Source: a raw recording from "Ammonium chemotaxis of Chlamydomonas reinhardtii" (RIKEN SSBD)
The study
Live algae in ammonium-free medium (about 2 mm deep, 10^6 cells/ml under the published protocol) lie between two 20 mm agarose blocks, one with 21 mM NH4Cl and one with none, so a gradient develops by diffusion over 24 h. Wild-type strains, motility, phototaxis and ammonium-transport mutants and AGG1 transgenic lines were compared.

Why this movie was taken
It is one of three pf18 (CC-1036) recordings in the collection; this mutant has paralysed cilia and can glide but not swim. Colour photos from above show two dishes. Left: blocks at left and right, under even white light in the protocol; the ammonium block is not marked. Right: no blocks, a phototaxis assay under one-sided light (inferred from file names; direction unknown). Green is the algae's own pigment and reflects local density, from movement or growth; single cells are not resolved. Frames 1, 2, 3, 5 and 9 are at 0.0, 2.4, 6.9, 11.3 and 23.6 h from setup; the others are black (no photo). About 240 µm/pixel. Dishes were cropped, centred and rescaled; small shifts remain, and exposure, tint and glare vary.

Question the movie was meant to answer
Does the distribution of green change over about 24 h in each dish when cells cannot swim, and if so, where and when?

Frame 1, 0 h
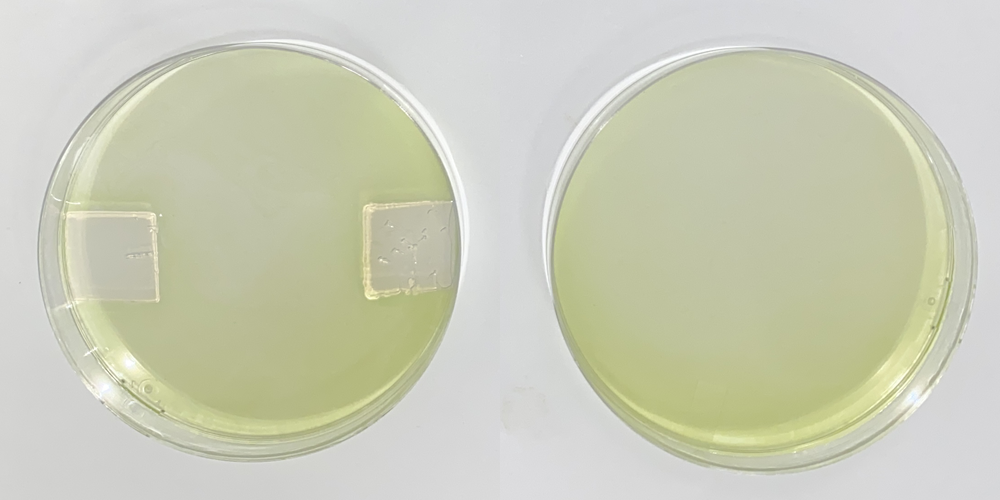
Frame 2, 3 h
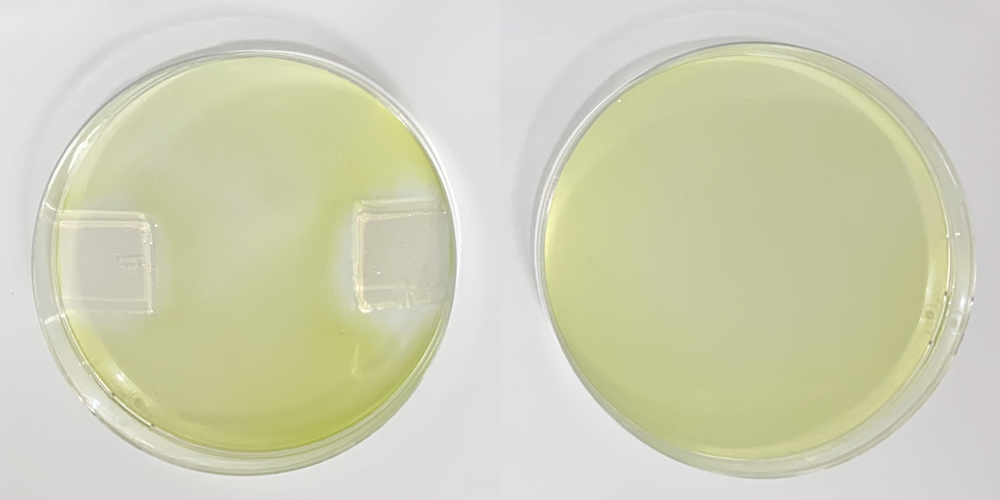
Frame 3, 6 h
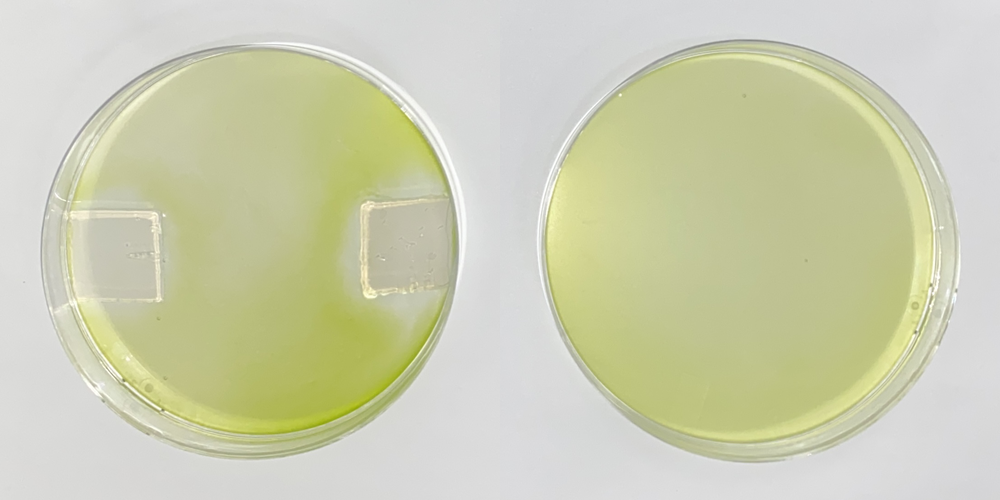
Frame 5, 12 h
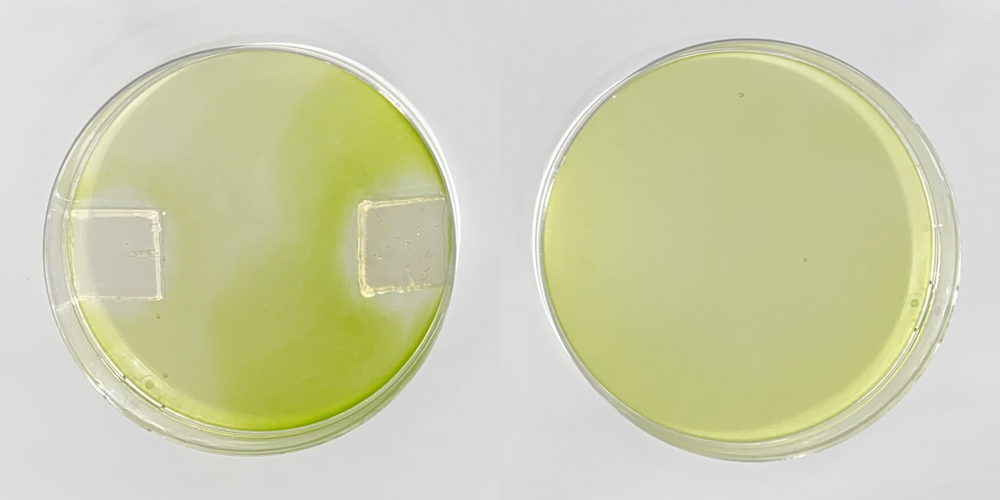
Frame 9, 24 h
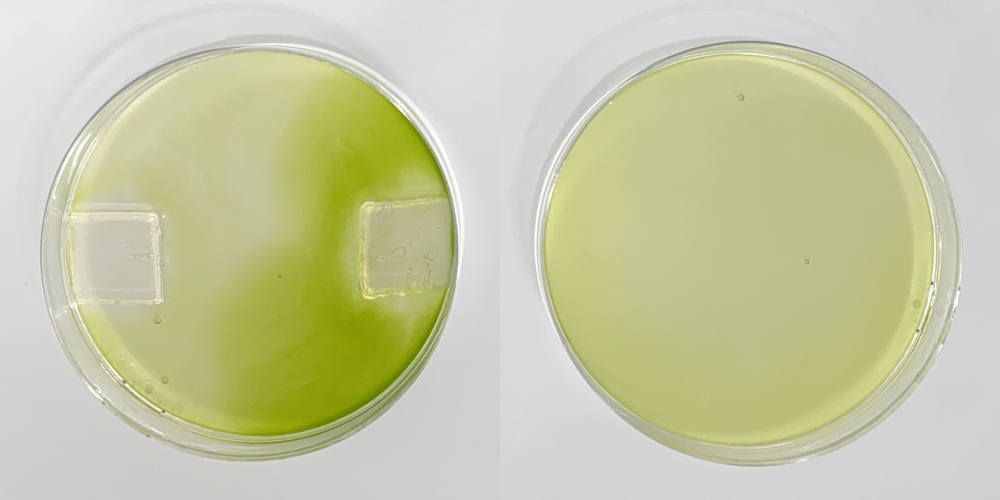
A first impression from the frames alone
The greening front is indented on the block axis, the reverse of simple spread from the block. Seen: the green belt is narrowest directly in front of the right block. A pale tongue of mid-dish medium points toward the block, and the two flanking lobes reach much farther inward, the lower one to about the dish midline by 11.3 h. Known: diffusion from a block face should give a front that is farthest out on the axis and bulges away from the block. Inference: ammonium and/or cells were probably carried sideways and along the wall by a circulation, perhaps with return flow on the axis or outflow from the opposite block, and growth then made that early pattern visible. The notes describe lobes but not that their shape conflicts with radial diffusion. If swimming strains show the same outline, a plume map could be mistaken for a behavioural response.

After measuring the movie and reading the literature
Algae greening front does not follow simple diffusion
In all five dishes of algae that cannot swim, the green zone beside the presumed ammonium block reached farther inward on at least one side of the block than straight ahead of it, the reverse of what diffusion alone predicts, which suggests, without proving, that moving liquid carried the ammonium.

Limits first. No tracer, ammonium map or velocity exists for these dishes, and no swimming strain was opened. The shape of the green front is measured; its cause is inferred. In the movie the reader watched, the claim as written fails: the front is not indented on the axis with lobes on both sides. It is one-sided.

Algae that cannot swim should turn green where ammonium lets them grow. If ammonium only diffused from the block, growth should reach farthest straight ahead. Dividing late by early absorbance to remove uneven seeding, I compared flanks with axis over many thresholds, reference frames, colours and alignments. The lower flank leads in 5 of 5 dishes, by median 3 to 17 mm. The upper leads in 3 of 5, clearly in two. In the main dish it lies 4 mm behind, as diffusion allows, while the lower is 8 mm ahead and reached about mid-dish by 11.3 h. At 2.4 h no off-axis lead exists.

Diffusion models put the axis ahead by about 4-12 mm over a wide range of diffusion and uptake rates. Letting the observed cells, including the dense belt before the block, eat the ammonium does not reverse this in any dish. Those are the strongest tests against simple spread.

Liquid motion is the best remaining explanation (0.7). Halos at both blocks show displaced cells, and a rough estimate makes a salt-driven current plausible. Fronts that barely moved from 12 to 24 h in two pf18 dishes fit uptake. But the lobes differ between dishes, and in pf14 11_22 the upper front jumped from 5 to 34 mm after 11.9 h, which does not suit early transport without a growth lag. Spreading ammonium over the right side in a model only straightens the front. Own-baseline fronts disagree in both pf14 dishes. The lower flank's lead in every dish, and the denser lower rim in no-block dishes, point to a shared bias such as tilt, which could act alone or steer a current. Sloshing in handling cannot be excluded.

Only afterwards, the paper: PMC10319813 does not describe the front in the passages read, but its dye spread about 32 times faster than published diffusion, blamed on image analysis with velocity set to zero. Convection would explain that too; this is my inference. Convection driven by dissolved chemicals released from a wall is known physics (PMC11924236). What is new is modest: a growth outline in paralysed algae that contradicts simple diffusion in five dishes.

Deciding test: dye and beads in cell-free dishes, levelled, undisturbed, with and without dilute gel, photographed every few minutes.

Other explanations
1. Diffusion alone from the block face: against, wrong sign on the lower flank in 5 of 5 and on both flanks in 3 of 5; for, main and pf14 11_11 upper flanks fit. About 0.05.
2. Cell belt consumes ammonium and shields the axis: modelled with observed cell maps, axis still leads in 5 of 5; uptake constants guessed, density from blue absorbance. About 0.07.
3. Uneven seeding, lighting, depth or dish tilt: for, lower rim is denser at 0 h and in the no-block dishes, and the lower flank leads in 5 of 5. Against, growth normalisation keeps the leads, and main's no-block lower region did not grow faster than the upper (0.395 to 0.503 against 0.209 to 0.412, a check, without ammonium). It cannot explain upper leads in pf14 11_22. About 0.13 alone; tilt could also steer a dense current.
4. Handling (setting blocks, lifting lids, moving dishes) sloshed liquid: fits variable one-sided lobes; this is liquid motion, about 0.2 of the 0.7, and cannot be separated with five photos.
5. Thermal, evaporative or meniscus flow: halos at both blocks; about 0.05 of the 0.7.
6. Gliding: two paralysed strains share the pattern and growth must still explain the greening; under 0.03 (inference).

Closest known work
Nearest opened: PMC10319813. Same assay, strains and dye spread much faster than diffusion; differs in fitting one dimension with no flow and not describing front shape. Left as new: the two-dimensional greening outline of non-swimmers, counted against diffusion models, and its reading as liquid transport. PMC11621555 (opened): follow-up lane assay called flow-free, dye D = 7.497e-5 cm2/s, which the authors call in concurrence with the reported value; pf18 response reduced; one-dimensional, no front shape. PMC11924236 (opened): simulations in which dense chemicals entering from a wall drive solutal-buoyancy convection in a 1 mm deep chamber, and it cites flow from a gel reservoir; same physics, no cells or growth. PMC11189932 (opened): no mention of convection, buoyancy or density. PMC11082159 (abstract only): buoyancy distorts radial reaction fronts. Checks found no algal case.

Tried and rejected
Symmetric axial indentation in the main movie: rejected, 0% of 264 settings. Absolute thresholds as sole test: confounded by denser lower seeding. Own-baseline fronts: reference strip can fall inside lobes; they go against the reading in both pf14 dishes and are reported. Growth relative to frame 5 is weak in all three pf18 dishes: main's axis front (10.0 at 1.5x) is ahead of the upper and behind the lower; other2 and other3 give short or missing fronts. Belt shielding and a wide range of uniform uptake and D: wrong sign. Pre-spreading ammonium over the right side: straight front, not a flank lead, so it is only a partial mechanism. 'Returning flow on the axis' and 'flow along the wall' could not be tested.

